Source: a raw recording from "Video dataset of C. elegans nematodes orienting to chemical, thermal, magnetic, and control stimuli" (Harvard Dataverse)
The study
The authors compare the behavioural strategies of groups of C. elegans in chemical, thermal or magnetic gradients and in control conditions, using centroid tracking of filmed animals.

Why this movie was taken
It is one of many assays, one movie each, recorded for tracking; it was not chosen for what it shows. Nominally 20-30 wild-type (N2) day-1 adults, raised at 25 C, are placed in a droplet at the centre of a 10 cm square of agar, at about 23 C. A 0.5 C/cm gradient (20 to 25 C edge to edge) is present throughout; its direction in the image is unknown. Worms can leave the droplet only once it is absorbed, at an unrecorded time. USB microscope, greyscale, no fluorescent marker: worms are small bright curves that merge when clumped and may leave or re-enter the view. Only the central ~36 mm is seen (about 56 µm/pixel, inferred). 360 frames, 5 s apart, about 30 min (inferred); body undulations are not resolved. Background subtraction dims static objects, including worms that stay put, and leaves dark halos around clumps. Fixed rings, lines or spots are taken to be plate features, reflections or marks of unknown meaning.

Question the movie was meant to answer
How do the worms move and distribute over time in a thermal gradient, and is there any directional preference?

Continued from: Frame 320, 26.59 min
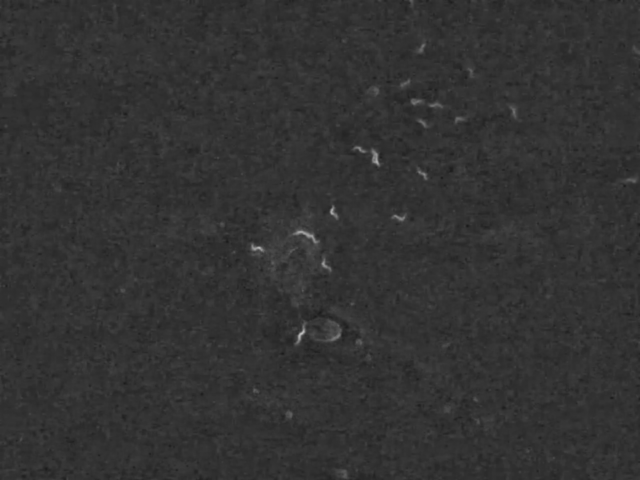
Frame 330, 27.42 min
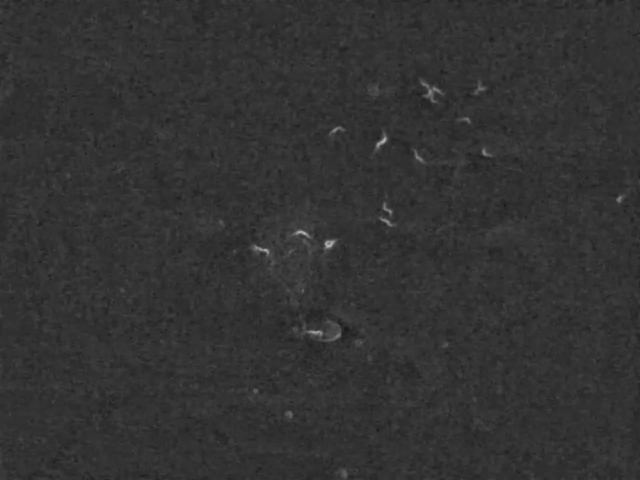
The burst-side worms are again gathering in brief contacts, so outward drift has stalled. An outermost worm went slightly farther out, lingered, then turned and ran inward at about 0.2 mm/s, probably joining two others in a three-worm contact 11-12 mm from the old clump site. About six animals are now 10-14 mm out, against about eight before, with no clear net advance.

Near the site, the worm that had joined the arched animal curled against it, left after 27.00 min, and crawled about 4 mm at roughly 0.16 mm/s to lie beside another. A free worm instead turned back; it and a site worm both coiled near 27.00 min, then reopened and met in a tight knot. The pair about 6 mm out parted: one moved roughly 1.5 mm, coiled for some 5-10 s and reopened, while its partner stayed.

The former partner coiled and uncoiled without travelling, so it can bend strongly yet gains no ground. The ring animal also coiled again, then shifted onto the ring. Turning and mutual encounters still explain these movements better than steady thermal steering.

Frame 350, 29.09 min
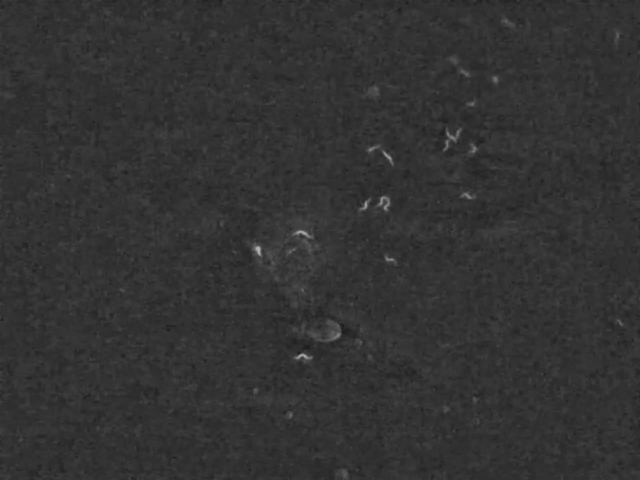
The last mobile worms have left the old clump site, and the burst-side population is widening without moving as one group. The knotted pair from 27.42 min disentangled, crawled out together only about 2 mm in a minute, then parted by 28.84 min. This fits slow local search or residual wetness, followed by freer crawling. Only the arched worm and the former partner remain there; the partner has curled up again without travelling.

Farther out, the three-worm contact broke within 15 s, and other small groups formed and parted; another two or three worms now touch about 10 mm out. At least four worms lie beyond 13 mm, against about one or two before. One probably ran outward at over 0.1 mm/s to the field edge, while another seems to have turned inward.

The ring worm crawled about 1.5 mm off the ring, coiled, reopened and stalled.

Most animals still share one side. This may include weak thermotaxis, but their winding, opposing courses do not separate it from exploration after a shared exit.

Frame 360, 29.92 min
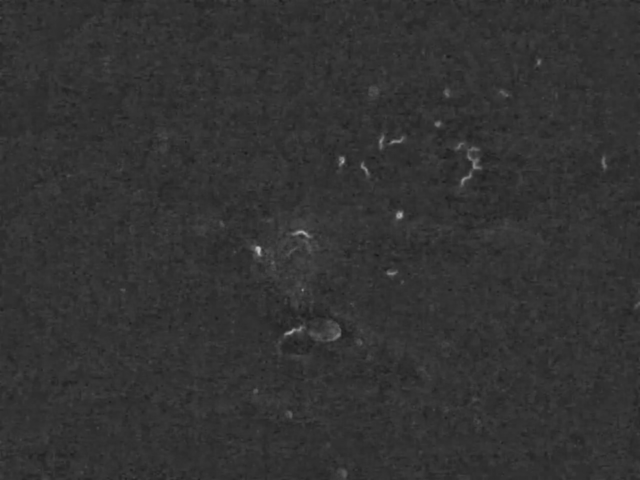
The burst-side worms end the recording still turning and meeting, with no net advance outward. About 11 mm from the old clump site, a nearby worm joined the contacting group, which closed into a small loop by 29.67 min, then strung out into about four bodies. Nearer in, five worms regrouped briefly; one moved about 1.5 mm, slightly inward, then coiled tightly by 29.92 min, perhaps an omega turn. A distant worm ran to the field edge, then probably turned back inward at about 0.2 mm/s, while the farthest outward animal disappeared, probably leaving.

The ring worm, stalled earlier, crawled an arc of about 2 mm back to the ring, its steadiest movement yet, so its stalls were not lasting paralysis. The arched worm and former partner stay put.

After 30 min the group is strongly lopsided. Release direction and local search can account for this; weak thermotaxis remains possible, but without the gradient's direction or a matched control this movie cannot establish it.

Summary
*C. elegans* crawls in runs broken by reversals and deep turns. In other work, AFD and AIY neurons bias these manoeuvres by temperature changes sensed while moving. Here, release from the droplet governed the first two-thirds of the movie. At 0.00 min most worms were packed in one clump with two outside; those two were running at about 0.25-0.3 mm/s by 0.75 min, and one looped back to touch the clump at 2.83 min. The clump rounded up, began exchanging worms with the agar around it from about 4 min, and shed them in bursts near 11, 14 and 17.5 min. It regathered between bursts, probably through surface tension in a shrinking liquid film, though entanglement may have helped. It broke up between 20.3 and 21.5 min, and its last knot disentangled by about 23.2 min. Freed worms alternated runs with turns, coils and brief contacts, mostly on the side facing away from the oval ring. By 26.59 min about eight were 10-14 mm out, but drift later stalled. At 29.92 min the group was lopsided, with two worms near the old site and one by the ring.

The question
Partly. The movie shows clearly how the worms move and distribute: confinement (0.00 and 10.92 min), staggered release and local search (20.00 min), then a spread skewed to one side (24.42 and 29.92 min). Directional preference is not established. The asymmetry is strong, with about a dozen worms on one side at 24.42 min, and positive thermotaxis could contribute. In one no-stimulus recording of this collection the leavers pointed in almost all directions by the end, and in a second only a few had left. But two other thermal recordings disagreed, one as one-sided as this and one much less so. Here most worms emerged on the favoured side, although at least one crawled round to it from the opposite side; the two earliest runners headed in largely opposite directions, and later animals often turned back. The gradient's direction is unknown, worms leaving the view go uncounted, and free crawling by most lasted under ten minutes. Elsewhere, positive thermotaxis appears only under restricted assay conditions (PMC7644224), and worms can hold a heading for tens of minutes with no stimulus (PMC3818405).

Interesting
First, release was cyclic: worms escaped in bursts while the rest regathered, at times into a disc, and this stopped after about 21 min. One no-stimulus recording also spread arms and closed up again, so the cycle needs no gradient. Capillary confinement could set the start of behaviour and each animal's initial heading. I am fairly confident of the cycles, less so of the cause. Varying droplet volume, or filming the liquid edge while rotating the gradient, would test it.

Second, leavers used a common corridor, sometimes in file (21.92 min), and met repeatedly, usually parting within tens of seconds. Moist tracks, chemical traces or mere crowding could explain this. I am confident of the meetings, unsure of any attraction; several leavers returned to the clump. Comparing contact times with simulated independent walkers, and releasing worms singly onto fresh or used agar, would help.

Third, some animals stayed put for minutes while bending. The ring worm recovered, but the former partner coiled without travelling and the arched worm remained. Residual wetness, injury or a dwelling-like state are possible; confidence in the cause is low. High-resolution posture imaging, then transfer to dry agar, would separate these.

